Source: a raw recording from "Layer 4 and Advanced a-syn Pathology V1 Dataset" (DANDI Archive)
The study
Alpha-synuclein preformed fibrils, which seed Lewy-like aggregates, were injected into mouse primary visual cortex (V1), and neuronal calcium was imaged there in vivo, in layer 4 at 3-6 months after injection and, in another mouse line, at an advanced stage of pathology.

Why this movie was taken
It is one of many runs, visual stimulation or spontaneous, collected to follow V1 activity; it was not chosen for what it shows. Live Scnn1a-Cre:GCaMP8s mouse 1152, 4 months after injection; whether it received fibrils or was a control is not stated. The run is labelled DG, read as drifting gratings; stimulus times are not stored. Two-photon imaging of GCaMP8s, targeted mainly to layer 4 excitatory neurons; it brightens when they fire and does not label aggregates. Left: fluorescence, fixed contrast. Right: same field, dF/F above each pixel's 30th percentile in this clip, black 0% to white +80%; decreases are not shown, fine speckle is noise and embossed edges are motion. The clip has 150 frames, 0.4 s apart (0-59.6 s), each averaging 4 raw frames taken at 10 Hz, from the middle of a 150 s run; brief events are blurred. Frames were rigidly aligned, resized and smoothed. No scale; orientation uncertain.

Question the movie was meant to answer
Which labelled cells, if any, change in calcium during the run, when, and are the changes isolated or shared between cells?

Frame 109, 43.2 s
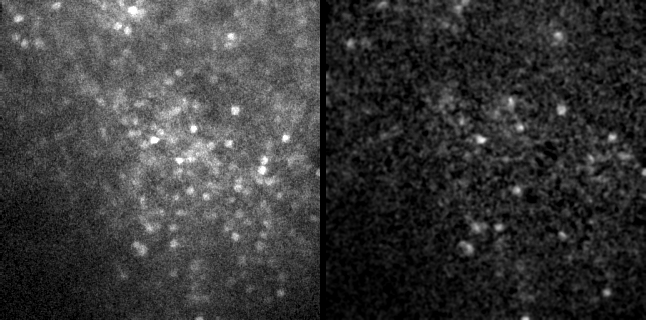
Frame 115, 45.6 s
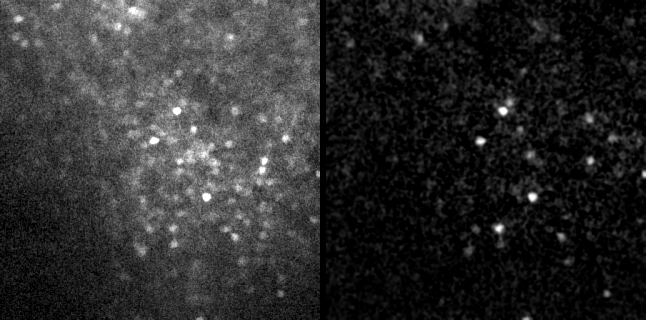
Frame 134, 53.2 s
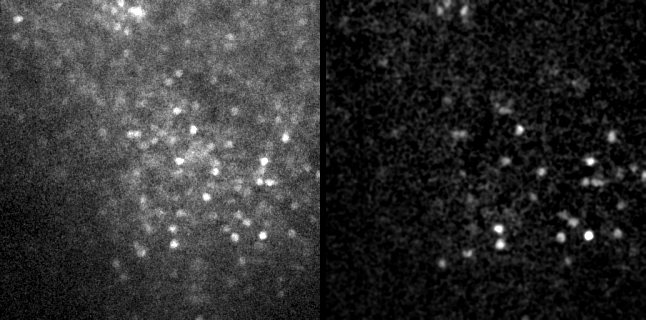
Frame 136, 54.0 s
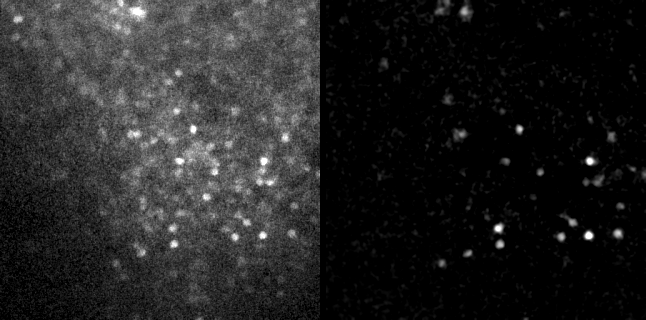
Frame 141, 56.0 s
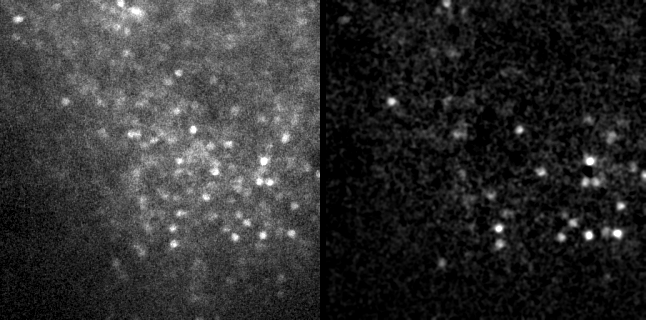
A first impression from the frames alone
Layer 4 seems to switch to a more active, more persistent state at the 43.2 s movement. Seen: before about 40 s most sampled frames contain only a few strong somata, often brief. From 43.2-44.0 s onward many compact somata are strong at once, several saturate, and several stay raised across more than one 4 s diffuse cycle. The change starts near the frame in which embossing shows slight tissue movement. Known: locomotion and arousal change the gain and ongoing activity of mouse V1. Inference: a behavioural state change could move the tissue and raise firing together; a lasting axial shift is the main alternative. The notes describe the cells one by one but do not treat this as one state transition.

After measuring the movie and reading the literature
Layer 4 gradually changes its active cells
In the last third of a one-minute recording from one mouse's visual cortex, 36 of 186 traced cell spots became brighter and 23 dimmer; the change built up over many seconds rather than at one moment, and whether the animal's behaviour caused it could not be tested.

The boldest claim kept is narrow: in one clip from one mouse, 36 of 186 traced layer 4 cell spots brightened and 23 dimmed by more than 0.1 dF/F in the last 15 s, against a quieter middle period. Strongly active spots rose from 7.0 to 18.4 on average, and plateaus longer than 8 s went from 2 and 0 to 12 in successive 20 s blocks. The tests for its cause could not be run: running, pupil, stimulus times and depth are not stored. The one available proxy, tissue movement, came out against a simple link here (r 0.25, p 0.15).

The first reader was right about more and longer activity, and wrong about one switch across the whole population. A ramp from about 34 s beats any step, and cells rise between about 37 and 52 s. Movement begins near 38.8 s and is as strong at 0-9 s. Most cells and the neuropil stay level. Only the identity of active cells changes most sharply near 44 s.

Could processing have made it? Averaging to 0.4 s blurs brief events and makes plateaus smoother. The fixed display limit clips bright cells, and spots never much clipped show a smaller rise, 4.8 to 8.9 of 153. The 60 s excerpt hides whether this is rare within the run. None creates the rise, which survives changed baselines and cell selections.

A small focus shift is the serious artefact. Static pixels and some quiet floors do change. Spot widths and centroids do not, and texture correlations across the change (0.939-0.959) lie just below those within epochs (0.961-0.973), but without a z-stack the sensitivity is unknown. Staggered onsets and several independent time courses favour real firing.

A behavioural state is my leading but modest choice. The late pattern was partly present in the jittery first 6 s, above all 62 quiet windows, and motion tracks activity in both other runs of this mouse. A returning focal plane would give the first result too. In the same-field spontaneous run the two groups oppose each other only on slow time scales, and not after detrending.

No other movie, 0 of 5, shows the same rise, although long plateaus occur in both other runs of this mouse. Nearest in print is PMC9512619, where a filmed movement gives sustained risers and fallers, layer 4 included. What remains new is one unexplained slow instance. Nothing here bears on fibrils, since injection status is unknown.

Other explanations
1. Slow ensemble drift or stimulus sequence, not behaviour: about 30%. For: pattern splits beat shuffles in all 6 movies and motion-count r is weak here; 4, 8 and 12 s neuropil cycle suggests repeated stimuli, and different gratings recruit different cells. Against: plateaus outlast several cycles; stimulus times absent, so untested.

2. Small axial shift explaining most of it: about 22%. For: cells brighten and dim near movement; static pixels change reproducibly (split-half r 0.63, versus 0.39 for an earlier pair) and gradually; interleaved halves correlate 0.982 within each epoch, 0.958 across; 49 ROIs changed quiet floor by >10%, against 18 in the earlier pair; the first-6-s similarity and the spontaneous-run result would also follow from a returning plane. Against: separate windows correlate 0.939-0.959 across and 0.961-0.973 within epochs; spot width, median centroid and median floor hardly change; staggered onsets. These image tests have no known-depth positive control, so their sensitivity is unknown.

3. Lateral motion, display scaling, ROI selection or baseline choice: about 3%. Shifts are at most about 0.5 px; contrast is fixed; no repeated frames; the increase survives 12 baseline/neuropil settings and four ROI selections.

4. Fibril pathology: untestable, injection status unknown, one mouse.

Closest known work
Nearest, opened in passages: PMC9512619. Fidgets in mouse visual cortex, 20,253 neurons including layer 4 and Scnn1a: 12% active (sustained rise), 13.9% phasic, 21.3% depressed. Same: sustained risers and fallers together. Differs: behaviour filmed, many repeats, GCaMP6f, healthy mice. Left as new here: only a single slow instance in a fibril-study mouse, over tens of seconds, without behaviour.

PMC5030095 (opened, passages): locomotion raises excitatory signals in V1 during gratings, with layer 4 not significantly different from layer 2/3. Differs: running measured.

PMC7318612 (opened, passages): z-motion during running makes V1 synaptic ROIs brighten and dim oppositely; larger structures such as somata change relatively little. Artefact precedent.

PMC8643497 (opened, passages): fibril-seeded mice, layer 2/3 somatosensory cortex, more spontaneous and whisking-linked activity. Differs: region, layer, controls.

PMC11888233 and PMC5289925: abstracts only.

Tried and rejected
Single step at 43.2 s: rejected by ramp fits, threshold-dependent change points and per-cell onsets. Overall gain increase: not supported, since neuropil is level and 23 of 186 cells fall. My first draft said about as many fall as rise; that used unequal cuts and is corrected to 36 up, 23 down. My first draft also leaned on opposed groups in the spontaneous run; detrending removed it. ROI selection, baseline and clipping as sole cause: rejected, though clipped ROIs contribute much of the size. Control split 6-21 vs 21-37 s: 5 ROIs rose >0.15 and 7 fell >0.1, so some turnover is ordinary. Whole-plane change: not supported; a small shift remains open. Spatial difference (risers about 51 px further right, p 0.009; y p 0.07): uncorrected, not pursued. Run 16238921 did not register to this field (r 0.03), so groups could not be tested there.

